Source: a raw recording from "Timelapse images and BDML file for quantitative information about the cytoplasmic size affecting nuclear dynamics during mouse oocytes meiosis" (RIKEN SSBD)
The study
The authors follow mouse oocytes with normal, experimentally halved or doubled cytoplasm through meiosis I by 3D confocal time-lapse, to test whether cytoplasm size affects the acentrosomal spindle and chromosome alignment.

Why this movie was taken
It is one of several live recordings used to track chromosomes and judge their alignment. This oocyte's cytoplasm size is not recorded, and no genotype is stated. Magenta: chromosomes (H2B-mCherry). Green: kinetochores (2mNeonGreen-CENP-C). The spindle is unlabelled and may be seen side-on, tilted or end-on. Single panel, a 30 µm field around the chromosomes, smaller than the cell; 0.119 µm per pixel. 61 frames, 3 min apart, 0 to 180 min from the first frame; time of nuclear envelope breakdown is unknown and only part of meiosis I may be covered. Each frame is a maximum projection of 17 planes 1 µm apart, lightly smoothed, with fixed contrast, so depth is lost. No timestamps; the series was reversed because companion series are numbered backwards, and its direction is inferred, not confirmed. Whole-field shifts may be microscope re-centring.

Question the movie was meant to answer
How do the chromosomes and their kinetochores move and become arranged relative to one another over time, and does their behaviour differ from one chromosome to another?

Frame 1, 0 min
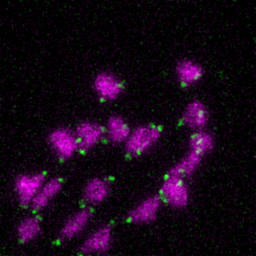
Each chromosome body in this mouse oocyte is probably a bivalent: two homologous chromosomes, each a pair of sister chromatids, held together by chiasmata. CENP-C marks the kinetochores. In meiosis I the two sister kinetochores of each homolog normally act as a unit, so a correctly attached bivalent has its two kinetochore pairs pulled toward opposite poles. Mouse oocytes lack centrioles. Their spindle is built by many microtubule-organizing centres, motors and chromosome-derived signals, and it becomes bipolar slowly while attachments are made and corrected. The recording asks how uniformly bivalents reach alignment, within a study of whether cytoplasm size matters.

Here the chromosomes are condensed but not gathered into a plate, which fits prometaphase. About 17 of the expected 20 can be separated, spread over most of the field, with some in a curved row and two well apart from the rest. Their states differ. Several in the lower part are elongated along a similar oblique axis, with CENP-C at opposite ends, suggesting that opposing forces already stretch them. Others are rounder, with kinetochores off to one side or over the chromatin, so they may be unstretched or simply tilted in depth. A shared axis hints at spindle polarity, but the spindle itself is unseen.

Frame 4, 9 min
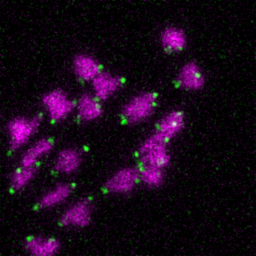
The bivalents are still in prometaphase, shifting relative to one another without forming a plate. Most of the group's movement is shared, so it may be stage re-centring; it also brings another bivalent into view at the lower edge. Beyond that, two stretched bivalents in the lower left nearly overlapped by 3 min and then slid apart again to more than 4 µm between centres, and the pair outside them closed, parted and closed again. This looks like back-and-forth movement along their common axis, as if attached to opposing microtubules.

The body near the middle stays stretched, with CENP-C 4–5 µm apart at opposite ends. Each end often shows two dots, which could be the sister kinetochores of one bivalent or the kinetochores of two overlapping bivalents.

At the edge of the group, several bivalents hold both kinetochore pairs on the side facing the sparse middle, with their chromatin outward. In mouse oocytes elsewhere, chromosomes move along the spindle surface to the rim of the future equator, forming a prometaphase belt (PMC12457643). That may explain the off-side kinetochores noted earlier, although depth is lost.

The outlying bivalents now differ. One met the upper arc by 6 min and stays in contact with it. The other remains apart, and a bivalent at the end of the curved row has come loose beside it, about 2 µm clear of other chromatin.

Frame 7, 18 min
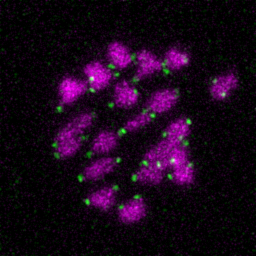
Individual bivalents are being moved along a shared axis while already under tension, so alignment is still being negotiated in prometaphase. The stretched body near the middle parted into two bivalents along their long axes, with centres about 2 µm apart at 12 min and 4.5 µm at 15 min, before closing slightly to about 4 µm. This favours two overlapping bivalents over resolved sister kinetochores for the paired dots at its ends. Each now has CENP-C signals at opposite ends, and the slim one stayed nearly 4 µm between kinetochores. That fits bi-oriented bivalents shifting as units between opposing microtubules, though tilt in depth could add to it. In the lower left, the outer pair parted to about 5 µm by 12 min and overlaps again.

Meanwhile the whole set drew in along the stretch axis, from about 30 to 23 µm, although a changing tilt could contribute. One of the two remaining outliers came in, and its centre is now about 3.5 µm from a bivalent of the upper arc. The one that had come loose from the curved row was left behind: its gap to the nearest chromatin grew from about 2 to 3.5 µm, with its CENP-C signals only about 2 µm apart.

Rounder bivalents along the arc and at the bottom still mostly hold kinetochores inward, supporting a belt around an unseen spindle. No plate has formed.

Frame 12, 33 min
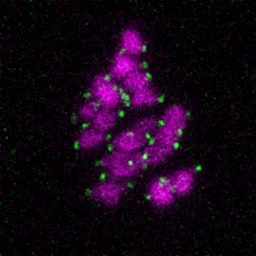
The remaining isolated bivalent has now congressed, and the bivalents as a whole have gathered toward a common region, though they do not yet form a tight plate. Relative to the rest, the isolated bivalent travelled roughly 5–6 µm between 21 and 30 min, mostly along the shared stretch axis. Its kinetochore pairs first sat on one flank, then crosswise to that axis. By 27 min they lay on opposite sides along it, and their spacing grew from about 2 to 3 µm. This fits a bivalent that was carried in while gaining opposing attachments, although rotation in depth could contribute.

The other bivalents behave differently: many were already stretched along the axis and slid past one another. Together these movements narrowed the set along that axis by about a third, from roughly 23 to 15 µm, mostly after 24 min, while it stayed about 20 µm long across it. That is what congression toward a shared equator would do, though a changing tilt could add to it. The bivalents remain staggered, and CENP-C signals from neighbouring bivalents meet between the upper columns. Upper and lower rounder bivalents still show off-side kinetochores, consistent with the belt. Some bivalents overlap, so not every one can be followed individually.

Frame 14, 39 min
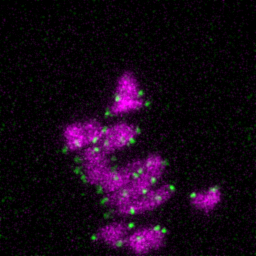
Attachment is still being revised, and congression is not uniform or permanent. One bivalent at the lower edge, beside a neighbour at 33 min, has broken away: corrected for the group's shared shift (possibly re-centring), it moved about 2.5 µm along the shared stretch axis by 36 min, then about 1 µm more. Both its kinetochore pairs now lie on one flank, about 1.7 µm apart at 36 min and 2.6 µm at 39 min, rather than at clearly opposite ends. It was probably pulled toward one pole after losing, or never gaining, a stable opposing attachment, although tilt could mimic this. Overlap leaves unclear whether it is the bivalent that congressed earlier.

Its former neighbour instead moved closer to the other lower bivalent. The uppermost two keep CENP-C on opposite sides, with chromatin bulging outward, consistent with opposing pull in a belt. Central bivalents overlap more, but the group remains as long and staggered, so no plate has formed.

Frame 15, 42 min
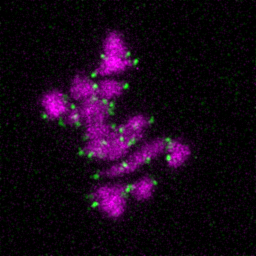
The bivalent that broke away has reversed. After removing the roughly 5 µm shift shared by the group (probably re-centring), it moved almost 2 µm back along the stretch axis. Its nearby CENP-C signals now face the other chromosomes, with chromatin trailing. This suggests its kinetochores caught microtubules drawing them inward, although attachment remains unseen and one signal could belong to the slim bivalent touching it. Opposing stretch is not evident, so bi-orientation is uncertain.

At the opposite flank, an upper-left bivalent moved out about 1.5 µm along the same axis, separating from its neighbour, with CENP-C still on opposite sides. The lower bivalents also rearranged; whether they passed or overlapped cannot be resolved at 3 min intervals. The uppermost two barely changed in spacing or orientation, consistent with steadier attachments. Congression therefore remains reversible and chromosome-specific, without a plate.

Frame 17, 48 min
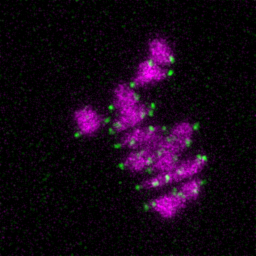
The bivalent that broke away has apparently been pulled back into the group, after first reversing again. Relative to its neighbours it moved outward about 1.5 µm by 45 min, with one CENP-C signal facing inward and the other over its chromatin. By 48 min that flank is empty, and the slim band beside it carries about six CENP-C signals instead of four. It probably travelled roughly 3–4 µm inward in 3 min, as microtubule-driven congression could do, although loss from the imaged depth cannot be excluded. The four earlier signals suggest that what I called one slim bivalent was already two overlapping ones.

The lower bivalents separated, then closed up again. The upper-left bivalent remains outside, yet its apparent kinetochore pairs lie at opposite ends, about 3.8 µm apart: bivalents can be stretched without being aligned. Elsewhere, the neighbouring upper pair has overlapped into a narrower column. Most bivalents now form a looser, staggered row across the stretch axis, closer to a plate but still incomplete.

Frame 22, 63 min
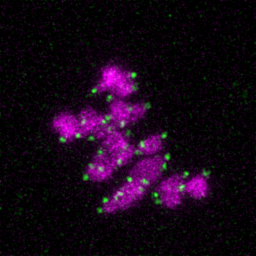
The bivalents have opened gaps among themselves instead of tightening into one plate, so congression is still uneven. From 51 to 57 min the loose row split into staggered groups around a chromatin-poor gap about 3 µm wide, which partly refilled by 63 min. The set as a whole did not disperse: it stayed about 19 µm long, while its spread along the stretch axis went from about 14.5 to 13 µm. Its long axis turned by roughly 15°, closer to a right angle with the stretch axis. Bivalents sliding in opposite directions could open the gap, but a belt around the spindle seen at a changing tilt would look similar.

The slim band parted into two pieces placed end to end, supporting more than one bivalent there, then partly overlapped again. The lower pair separated, merged, and ended about 3 µm apart.

The upper-left outlier now touches a neighbour that moved out toward it. Its nearest CENP-C signals lie on one flank, so stable bi-orientation is doubtful. The uppermost two, which I called steadier, have shifted past each other and overlap, though CENP-C still marks opposite sides.

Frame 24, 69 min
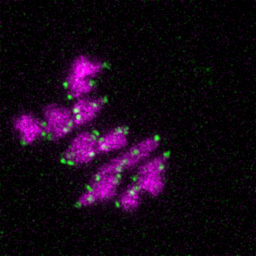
The bivalents have sorted into parallel files along their stretch axis, but files are not a plate: each bivalent still settles its position along that axis separately. By 66 min a chromatin-poor lane had opened between the upper and central bivalents, and it persists. Within files, bivalents lie end to end, with CENP-C signals clustered at their junctions, probably because microtubule bundles run along these tracks, though the spindle is unseen.

Neighbours moved in opposite directions. After 66 min the long band lengthened from about 10.5 to 12 µm as its upper end slid outward, while the outlying lower bivalent came inward by roughly 3 µm. What I called the lower pair now shows about six CENP-C signals, so it is probably three bivalents.

At the opposite flank, the upper-left outlier drew about 0.5 µm away from its neighbour; its nearest signals are not clearly at opposite ends, so bi-orientation remains uncertain. The uppermost two changed little.

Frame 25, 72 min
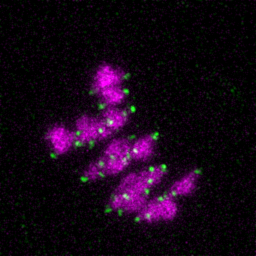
The bivalents continue to settle their positions file by file, with neighbouring files changing in opposite directions, so no common alignment force dominates yet. After removing a shared shift of about 3.5 µm (probably re-centring), the long band has shortened from about 12 to 8 µm: its upper end, which had slid outward by 69 min, moved back roughly 3 µm. That fits a bivalent reversing along its microtubule track. The central file instead lengthened from about 8 to 10 µm as a slim bivalent slid out at its lower-left end.

At the lower edge, one bivalent moved about 2 µm inward to join another, leaving the third alone and stretched, with CENP-C at opposite ends about 4 µm apart. The six signals there again support three bivalents.

The uppermost two slid about 1 µm past each other, each with CENP-C still on opposite sides, so they can move while bi-oriented. The upper-left outlier has not congressed. The chromatin-poor lane persists.

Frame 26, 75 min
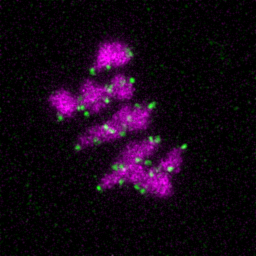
The bivalents are still shifting along separate tracks, and opposite ends of the group are changing differently. After removing a shared shift of about 3.5 µm (probably re-centring), a slim bivalent in the lower long band slid outward by roughly 1 µm. The lone stretched bivalent at the lower edge moved inward by about the same amount. Its apparent kinetochore spacing fell from about 4 to 3 µm, consistent with reduced tension or with tilt, though crowded inner signals make the pairing uncertain.

The uppermost two drew together across the stretch axis into one compact mass with CENP-C still on opposite sides. This opens a lane below them, probably because they shifted around the belt or overlap in depth while staying bi-oriented. In the central file, two upper bivalents now overlap, yet overall length remains about 10 µm: bivalents redistributed within the file without aligning.

The upper-left outlier remains beside its neighbour, with its nearest signals still along the inward-facing flank. No plate has formed.

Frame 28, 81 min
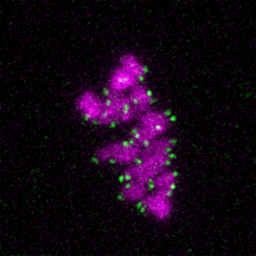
Congression has taken a clear step: the lower and central bivalents now lie more side by side, so a partial plate is emerging. By 78 min the separate files had broken up. The central file split, its inner part joining the lower group while a slim, stretched piece stayed outside on the outlier's side. Most lower bivalents now have CENP-C in two rough rows along opposite edges, about 6 µm apart, where that group spanned about 9 µm at 75 min. The whole set's spread along the stretch axis also fell, from about 12 to 10.5 µm, while its long axis turned by roughly 10°. Sliding toward a shared midzone under opposing pull would explain this, although spindle rotation or changing tilt could contribute.

Individual bivalents still lag. At the bottom, one separated at 78 min and rejoined by 81 min. The upper-left outlier overlaps its neighbour more but remains off the row. The uppermost two slid apart obliquely; one has two nearby signals on a single flank about 1 µm apart, so my earlier bi-oriented reading of that pair is less certain.

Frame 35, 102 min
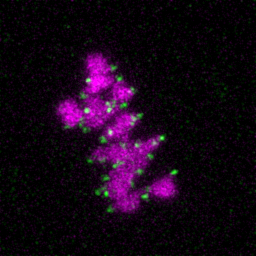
Bi-orientation has spread faster than alignment. By 84–90 min many lower and central bivalents lay side by side as parallel bars along the stretch axis, with CENP-C toward both ends. The slim piece left outside at 81 min was absorbed into this row, which ran roughly across the stretch axis at 90–96 min, like a plate seen edge-on. Opposing pulls on both homologs would produce this, although a tilting belt could contribute.

The order then slipped locally. Between 96 and 102 min one bivalent at the lower end drew about 1.5 µm farther from its neighbour and now stands apart. It has CENP-C at its outer corner and more on its inward side, roughly 4.5 µm away. If the inner signals are its own, it is stretched yet displaced toward one pole; otherwise, a one-sided pull is likely.

The upper-left outlier stayed off the row throughout, with uncertain attachment. The uppermost bivalents kept rearranging, while a central one remains stretched with CENP-C at both ends. Alignment therefore remains partial and chromosome-specific.

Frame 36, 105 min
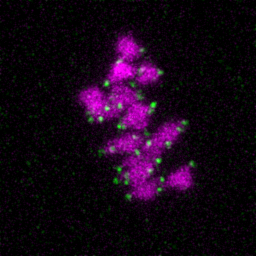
Bi-oriented bivalents are still sliding past one another along the stretch axis, so being under tension has not fixed their positions. After removing the group's shared shift (probably re-centring), the upper bivalents moved roughly 1 µm farther along that axis than the lower ones. Slight spindle rotation could also do this. Just below the central bar, two bivalents lying end to end slid apart. Their outermost CENP-C signals went from about 9 to just over 10 µm apart, loosening the row locally.

The central bar kept about 4–5 µm between the CENP-C clusters at its two ends, consistent with steady opposing pull. Each cluster now shows two dots, either sister kinetochores or two overlapping bivalents.

The displaced lower bivalent did not return, but its inward CENP-C now resolves into two signals. One is plausibly its own, between 4.5 and 5 µm from the outer one, which favours stretched but off-centre over a one-sided pull. The uppermost two separated slightly. The upper-left outlier still lags, its attachment unclear.

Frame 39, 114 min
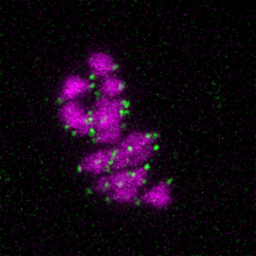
Alignment is improving locally while individual bivalents still leave the row, so opposing tension does not yet hold every chromosome at the midzone. The central bivalents, obliquely staggered at 105 min, stacked side by side by 111 min, with CENP-C in rough rows along opposite edges, as expected if opposing pulls draw them to a shared midzone.

Just above them, two bivalents then shifted along the stretch axis between 111 and 114 min. Measured against the nearly steady uppermost bivalent, the brighter one moved about 3 µm toward the outlier's side, while its neighbour moved roughly 2 µm into the vacated place. The displaced one apparently has CENP-C at opposite ends, about 4 µm apart versus 3 µm before. That suggests it slid while bi-oriented, though tilt could alter the spacing.

The outlier remains off the row. Below, the end-to-end pair has closed slightly, partly reversing its earlier separation, and the lower displaced bivalent still stands apart.

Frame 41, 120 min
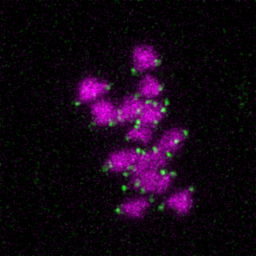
Bi-orientation now looks clear on bivalents that are still poorly aligned, so the oocyte's remaining problem is more one of positioning than of attachment. The bright bivalent that left the upper row by 114 min ended a further 3 µm from the uppermost one, mostly by 117 min, because each slid along the stretch axis in the opposite direction by about 1.5 µm. The bright bivalent's CENP-C signals stayed about 4 µm apart at opposite ends. The displaced lower bivalent likewise kept its two signals 4–4.5 µm apart throughout, strengthening the reading that it is stretched but off-centre.

Between 117 and 120 min another bivalent emerged beneath the lower group, also with CENP-C about 4 µm apart. It had probably been overlapped before, and may have slid around the belt while attached.

The central stack also loosened, partly undoing its alignment: the group's spread along the stretch axis grew by roughly 1 µm, while it stayed about 20 µm long across it. Upper bivalents shifted roughly 2 µm relative to lower ones, so spindle rotation or tilt may contribute. The older upper-left outlier's attachment remains unclear.

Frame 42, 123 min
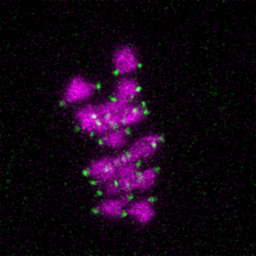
The two most displaced bivalents both moved back toward the rest, apparently still bi-oriented, so position is being corrected without visible loss of attachment. After removing a shared shift of about 2.5 µm (probably re-centring), the displaced lower bivalent moved roughly 2 µm along the stretch axis, closing on the newly emerged one beside it. Its two CENP-C signals travelled together, with spacing falling slightly from about 4.3 to 3.8 µm. The bright bivalent that slid outward until 120 min has reversed by about 1 µm, while its kinetochore spacing grew from about 4 to 4.8 µm. Stronger pull toward the inward pole would explain this, although less tilt could lengthen the spacing too.

The older upper-left outlier now overlaps the central bivalents more, but its crowded signals leave attachment unclear. These returns barely change the set as a whole: it still spreads about 11 µm along the stretch axis, stays about 20 µm long, and keeps a chromatin-poor lane between its upper and lower halves. It is a locally better-aligned row, not a plate.

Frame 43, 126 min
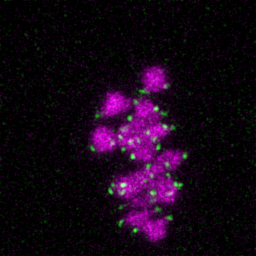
Correction is still working one bivalent at a time: two displaced bivalents keep returning while an older laggard slides out again. After removing a shared shift of roughly 3.5 µm (probably re-centring), the displaced lower bivalent moved about 1.5 µm further along the stretch axis and now lies side by side with its neighbour. Its CENP-C spacing rose from about 3.8 to 4.3 µm, so the earlier dip was no lasting loss of tension, or was partly tilt.

The bright upper bivalent also moved inward by about 1.5 µm with its kinetochores still almost 5 µm apart, while the bivalent beside it shifted about 1 µm the opposite way. Each moved as a stretched unit, which fits independent pulling on separate tracks.

The older upper-left outlier has pulled clear of the central bivalents, outward by roughly 1.5 µm. Its attachment is easier to read: one CENP-C signal at its outer corner and another near its inner edge, about 2.5 µm apart, suggest bi-orientation with less stretch, although tilt could shorten the spacing. The central lane has partly closed, but no plate has formed.

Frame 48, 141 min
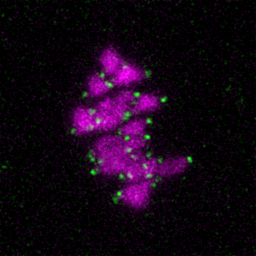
The bivalents are holding opposing attachments but not a shared midzone, so alignment has slipped back to a staggered state. The bright upper bivalent completed its return, overlapping the uppermost one by 132 min, and the mass they formed opened into three bivalents by 141 min.

Meanwhile, a slim bivalent slid out of the central group on the side opposite the old outlier. The distance between those two rose from about 6.5 to 9 µm by 138 min, then fell by 1.5 µm as the slim one rejoined. Its apparent kinetochore spacing stayed above 3 µm, which fits oscillation while bi-oriented. The old outlier again overlaps central bivalents, and its likely CENP-C signals, now about 3 µm apart, strengthen the bi-oriented reading, though crowding limits pairing.

Between 138 and 141 min a lower bivalent slid out about 2 µm, with signals about 3.5 µm apart if the nearer inner one is its own. The whole set widened along the stretch axis from about 11 to 12.5 µm, partly perhaps through tilt. No homologs have visibly separated.

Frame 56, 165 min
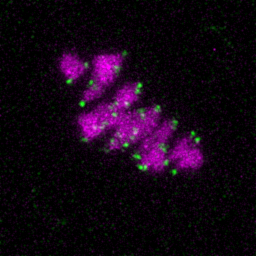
Alignment has recovered: after another loose phase, most bivalents now lie as parallel bars in a row across the stretch axis, with CENP-C in rough rows along opposite edges. The set was loosest around 147 min, at about 14 µm along that axis, and still staggered from 150 to 156 min. It then tightened by 162 min and now spans about 10.5 µm, against 12.5 µm at 141 min. Opposing pulls centring already bi-oriented bivalents would explain this, although less tilt would also sharpen the row.

The row and stretch axis turned the same way, by roughly 20–30°, so the spindle, or the whole oocyte, probably rotated.

The old outlier stood at the edge from 150 to 156 min, its two likely end signals between about 3 and 4 µm apart, which further supports bi-orientation. It still lies toward one pole. A slim bivalent opposite, with kinetochores about 4 µm apart at 150 min, was apparently reabsorbed.

Bivalents at both ends of the row keep their kinetochores inward and chromatin outward, supporting a persisting belt. Homologs remain unseparated.

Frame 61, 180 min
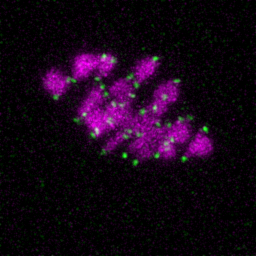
The bivalents have slipped back into staggered positions without apparent loss of opposing attachments. The row first filled in by 171 min. Two bivalents then slid out along the stretch axis, on the side opposite the old outlier, by roughly 2.5 and 1.5 µm, opening a chromatin-poor lane behind them by 177 min. Each keeps CENP-C at both ends, about 4 µm apart, so these are displaced whole bivalents, not homologs separating. The set widened from about 10.5 to 12.5 µm along that axis. The row's long axis turned by roughly 10–15° while the stretch axis changed little, so sliding along separate tracks explains the change better than rotation of the whole spindle, though tilt may contribute.

The broad body at the lower end split in two, so it was probably two overlapped bivalents, and the lower one kept shifting to and fro by about 1 µm. The bivalent at the opposite end shifted only about 1 µm in all after 171 min, with its kinetochores inward, supporting the belt.

If the inferred time direction is right, over 180 min opposing attachments became widespread while alignment repeatedly formed and slipped, one bivalent at a time. Neither a lasting plate nor anaphase was reached.

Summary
Without centrioles, the mouse oocyte must sort its bivalents while the spindle builds. Opposing microtubules presumably pull homologous kinetochores apart while chiasmata resist, and each bivalent slides until these forces balance. At 0 min condensed bivalents were scattered, with some already stretched along a shared axis and others with both CENP-C signals off to one side. One outlier met the others by 6 min, a second by 18 min and a third, which had come loose from the group, by 30 min. Between 9 and 33 min the set narrowed along the stretch axis from about 30 to 15 µm, the largest congression step seen. At 36 to 48 min one lower bivalent broke away and was apparently drawn back. By 66 to 75 min the bivalents lay in separate files. A partial row appeared at 81 to 96 min, with CENP-C toward both ends of many bivalents. From 114 to 126 min, displaced bivalents slid out and returned while apparently still bi-oriented. The row loosened by 141 to 147 min, tightened by 162 to 165 min, and became staggered again by 180 min. Neither a lasting plate nor homolog separation was seen. All this assumes the inferred time direction; the scattered-to-row order matches that of companion recordings whose direction was inferred from the order of meiotic stages.

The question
The movie answers partly. The bivalents passed from a scattered state (0 min) to a loose row with kinetochores toward opposite sides (90 to 96 and 165 min), but they slid repeatedly along the stretch axis and alignment slipped locally or throughout (57, 120, 147 and 180 min). Behaviour did differ: one bivalent left and apparently returned (36 to 48 min), another stayed off the row for long periods, and several slid while stretched (114 to 126 min). Those at the row's ends were not consistently steadier: the uppermost ones rearranged repeatedly, and one at the lower end was among the most mobile (96 to 126 min). Overlap, lost depth and 3 min intervals prevent continuous identification and secure kinetochore pairing. One oocyte of unrecorded cytoplasm size cannot test a size effect.

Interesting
First, stretch did not ensure alignment. At 120 min displaced bivalents kept kinetochores about 4 µm apart, so position may depend on forces beyond bi-orientation, such as immature kinetochore fibres or weak polar ejection. I am fairly confident of the pattern, not the cause. Tracking in 3D with labelled microtubules, then altering chromokinesins, would test it.

Second, bivalents at the row's ends often held kinetochores inward and chromatin outward (0, 42 and 165 min). This fits the prometaphase belt known in mouse oocytes. In other work, chromosomes in the inner part of the equator stretch earlier and oscillate more than those at its rim (PMC12457643). This movie shows no such clear contrast in mobility, perhaps because projection mixes inner and outer bivalents. Confidence is moderate for the belt and low for any difference in mobility. Tilt-corrected 3D views with a spindle marker would decide.

Third, a persistent outlier showed on average only about 3 µm between its likely kinetochores (roughly 2.5 to 4 µm, 126 to 159 min), versus about 4 to 5 µm in the displaced bivalents that could be followed clearly (114 to 126 min). It may be a particular chromosome or have a different chiasma position. Confidence is low, given tilt, overlapping ranges and uncertain identity. Chromosome-specific labels and chiasma mapping across oocytes would test this.

